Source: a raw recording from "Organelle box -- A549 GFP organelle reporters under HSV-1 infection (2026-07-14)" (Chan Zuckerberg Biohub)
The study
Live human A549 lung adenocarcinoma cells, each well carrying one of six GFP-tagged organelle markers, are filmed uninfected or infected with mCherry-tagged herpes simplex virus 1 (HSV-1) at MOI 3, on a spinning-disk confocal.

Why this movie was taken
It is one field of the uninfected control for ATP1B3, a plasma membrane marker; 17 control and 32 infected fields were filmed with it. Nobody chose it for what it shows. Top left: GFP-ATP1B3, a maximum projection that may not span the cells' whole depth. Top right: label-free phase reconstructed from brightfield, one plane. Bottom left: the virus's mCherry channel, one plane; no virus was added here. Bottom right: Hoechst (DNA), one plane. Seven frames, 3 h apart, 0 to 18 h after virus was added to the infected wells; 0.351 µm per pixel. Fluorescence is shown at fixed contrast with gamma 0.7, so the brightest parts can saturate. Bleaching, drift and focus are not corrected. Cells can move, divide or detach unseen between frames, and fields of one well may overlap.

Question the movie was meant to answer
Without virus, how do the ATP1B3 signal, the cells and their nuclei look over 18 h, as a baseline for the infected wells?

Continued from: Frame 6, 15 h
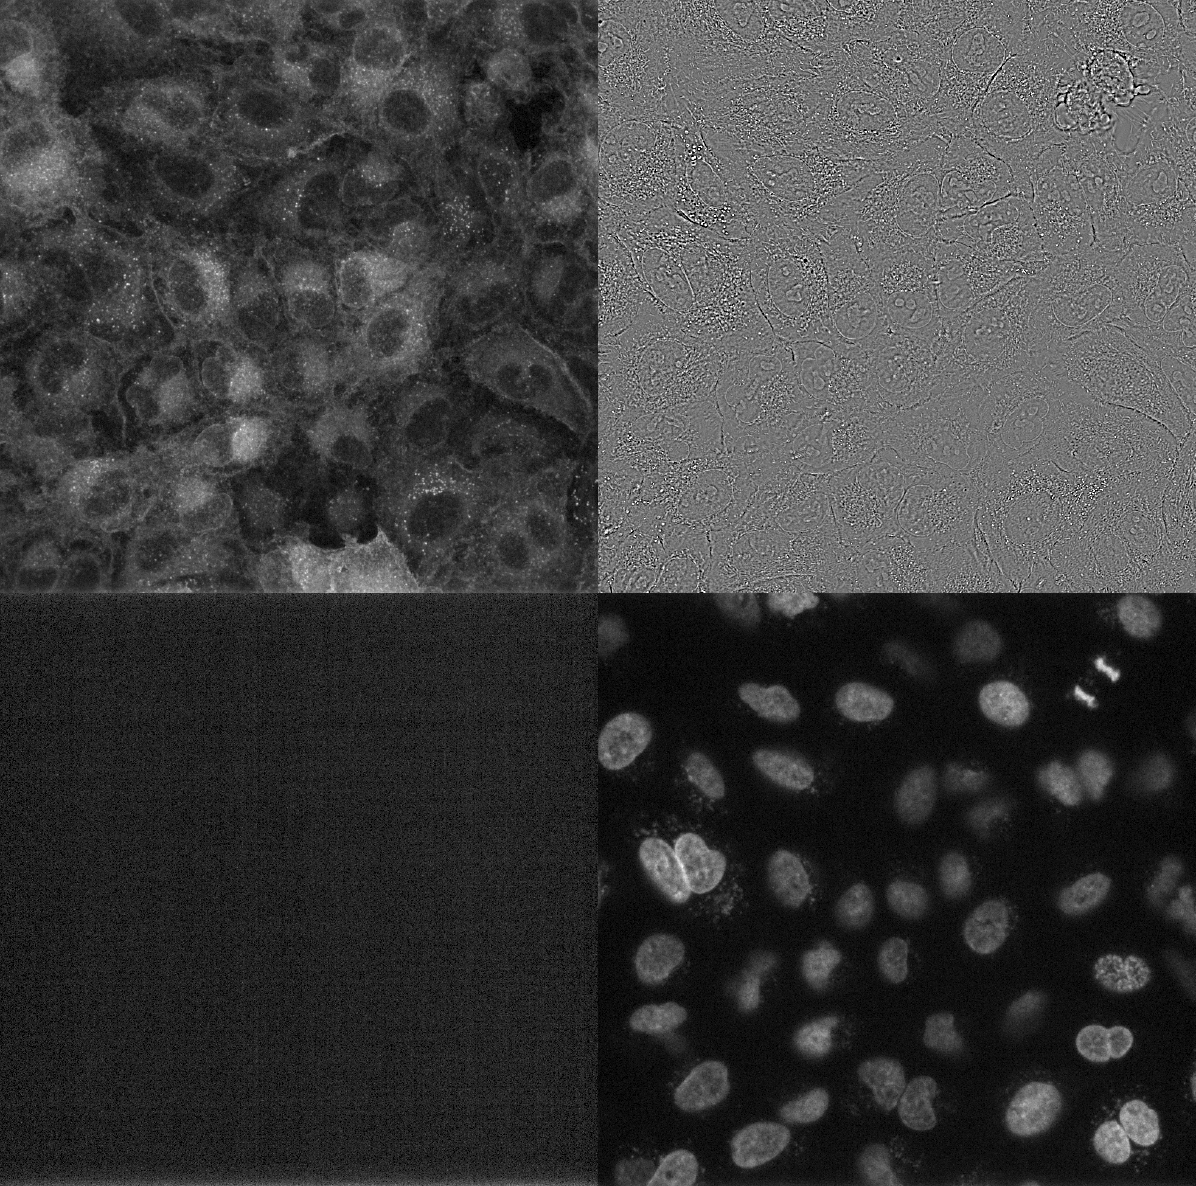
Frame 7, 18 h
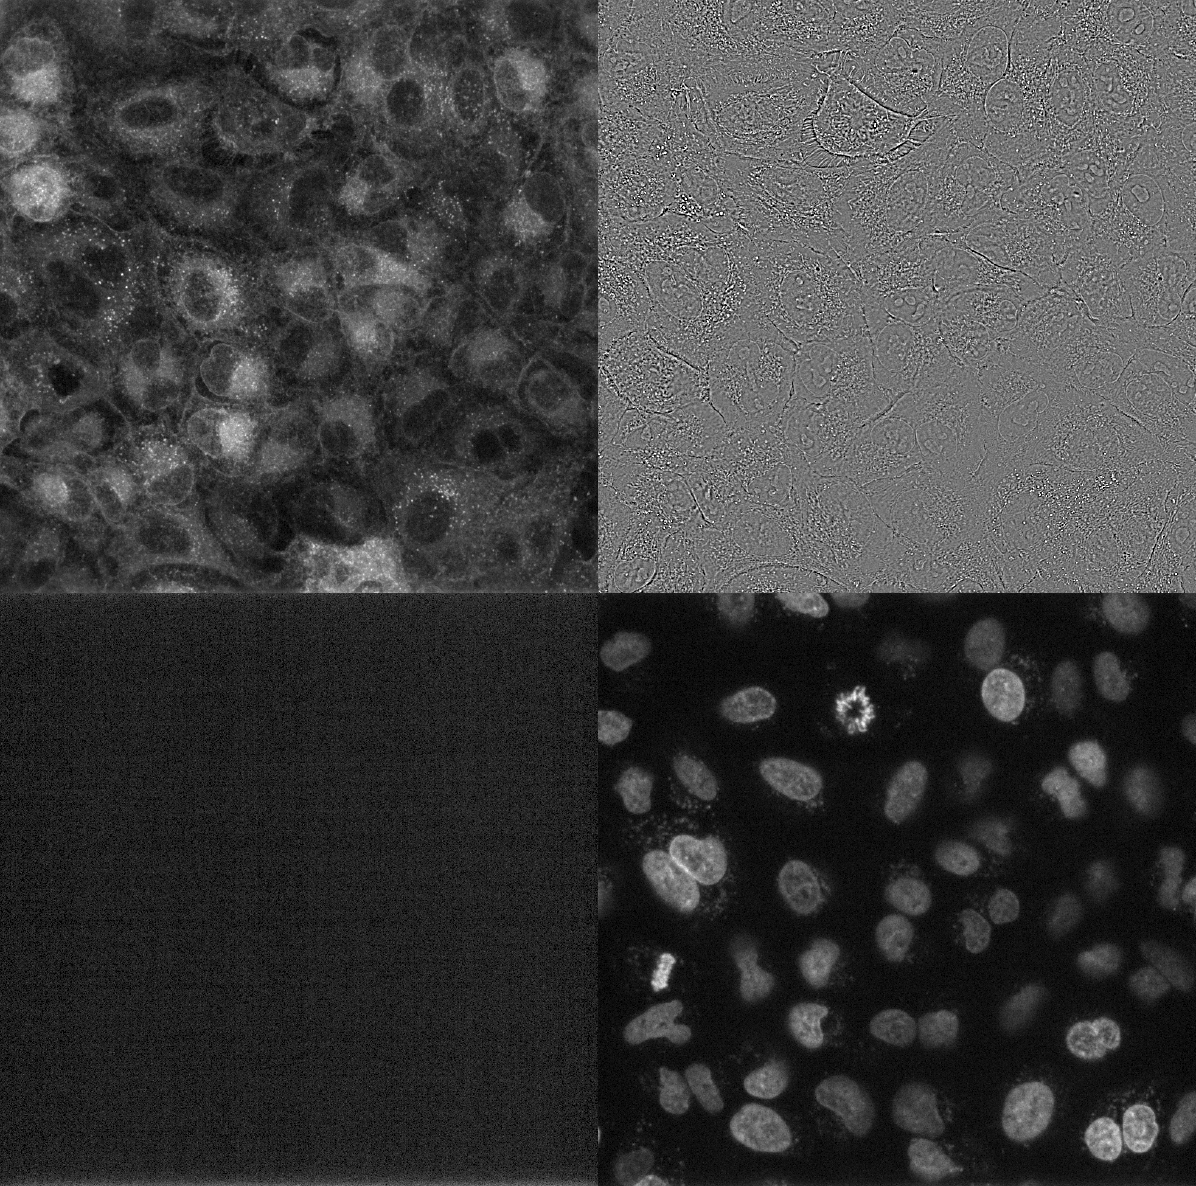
The uninfected cells are still dividing in a nearly confluent layer, with two now in mitosis. In one, an oval nucleus has become a rosette of condensed chromosomes, late prometaphase or metaphase seen along the spindle axis. ATP1B3 is no longer excluded from a clear nuclear area, fitting envelope breakdown, and phase shows fine retraction fibres still tethering the rounding cell. The other, at the left, has an edge-on metaphase plate, with a dark ATP1B3 patch where chromosomes probably exclude membranes.

The 15 h anaphase has probably given two dim interphase nuclei, and its opening has closed. The suspected prophase nucleus is gone, with smaller nuclei nearby, so it probably divided. Three other large nuclei have probably become pairs; the compact daughters at the left edge are bright in ATP1B3. A two-lobed nucleus at the lower right has coarser chromatin, possibly early prophase.

Without virus, then, this field's baseline is migration, gap closure and frequent division, with perinuclear ATP1B3 and lobed nuclei common. mCherry stays at background.

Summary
ATP1B3 is the β3 subunit of the Na⁺/K⁺-ATPase. It rides the secretory and endosomal routes to the plasma membrane, so its GFP tag shows contacts, ruffles, protrusions and internal membranes. At 0 h these uninfected A549 cells formed islands with free edges, and two rounded cells were probably dying. From 3 to 12 h the cells spread and migrated, probably by actin-driven lamellipodia. Cell-free area fell from about 16% of the field to under 1% at 12 h; small openings remained at 15 h and the layer was nearly confluent at 18 h.

Division became visible at 9 h, with a metaphase plate and probable daughters. At least six probable divisions followed by 12 h, separating chromosomes at 15 h, and a chromosome rosette plus a second plate at 18 h. Daughter nuclei decondensed and enlarged, and nuclei in the field rose from roughly 37 to 65. ATP1B3 puncta and sharp edges thinned within the first 6 h, before that burst; one-sided perinuclear signal was present throughout and became most conspicuous in the compact daughters.

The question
The movie answers it clearly for this field's general baseline, partly for ATP1B3. Without virus, cells stay attached, migrate, close gaps (0 to 12 h) and divide (9 to 18 h). Most nuclei stay oval with textured chromatin, but cleft, lobed and paired nuclei are common, and mitosis brings rounding and very bright DNA. None of these alone would indicate infection. No clear new death appears after 0 h, and mCherry stays at background. In two infected fields, by contrast, mCherry appears from 6 h, cells shrink and round until gaps cover about half the field, and chromatin retreats to the nuclear rim.

ATP1B3 per cell area dips by about a fifth by 9 h and then holds steady here, whereas in those infected fields it falls to about a third by 15 h. A modest early loss of ATP1B3 is therefore baseline; focus, bleaching, cell thickness and projection limits leave its cause open, and a few fields cannot give rates.

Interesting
1. One close pair of large nuclei at the left stays together from 3 to 18 h without visible division and without a clear ATP1B3 border between its members, so it may be a binucleate cell from failed cytokinesis; I am moderately confident. A second pair, at the lower right, is less convincing: at 3 and 6 h two nuclei there lie in separately outlined cells, and they come close only from 9 h. Similar close pairs also persist in another uninfected well. Test with z-stacks, a junction stain and longer tracking.

2. ATP1B3 puncta thin between 0 and 6 h in all four uninfected fields compared, before most divisions, so crowding by new daughters is unlikely to be the main cause. Endosomal ATP1B3 may be settling after plating or a medium change, or focus may drift as the plate warms. The loss is clear, its cause uncertain; a general move of ATP1B3 toward the nucleus is not supported, since the ratio of perinuclear to distant signal stays about the same. Test with Rab11 and LAMP1 co-labels, surface-only labelling and full z-stacks from the first hour.

3. Mitoses appear only from 9 h here, and clear ones only from 12 h in a second field of this well, but two fields from another uninfected well show them from 0 h. A late start is therefore not general, and chance or well history may explain it. A folded nucleus probably preceded the first metaphase, so folding may not block mitotic entry; this is tentative, because 3 h sampling misses divisions. Test with FUCCI and a lamin marker at 5 to 10 min intervals, with and without Hoechst.

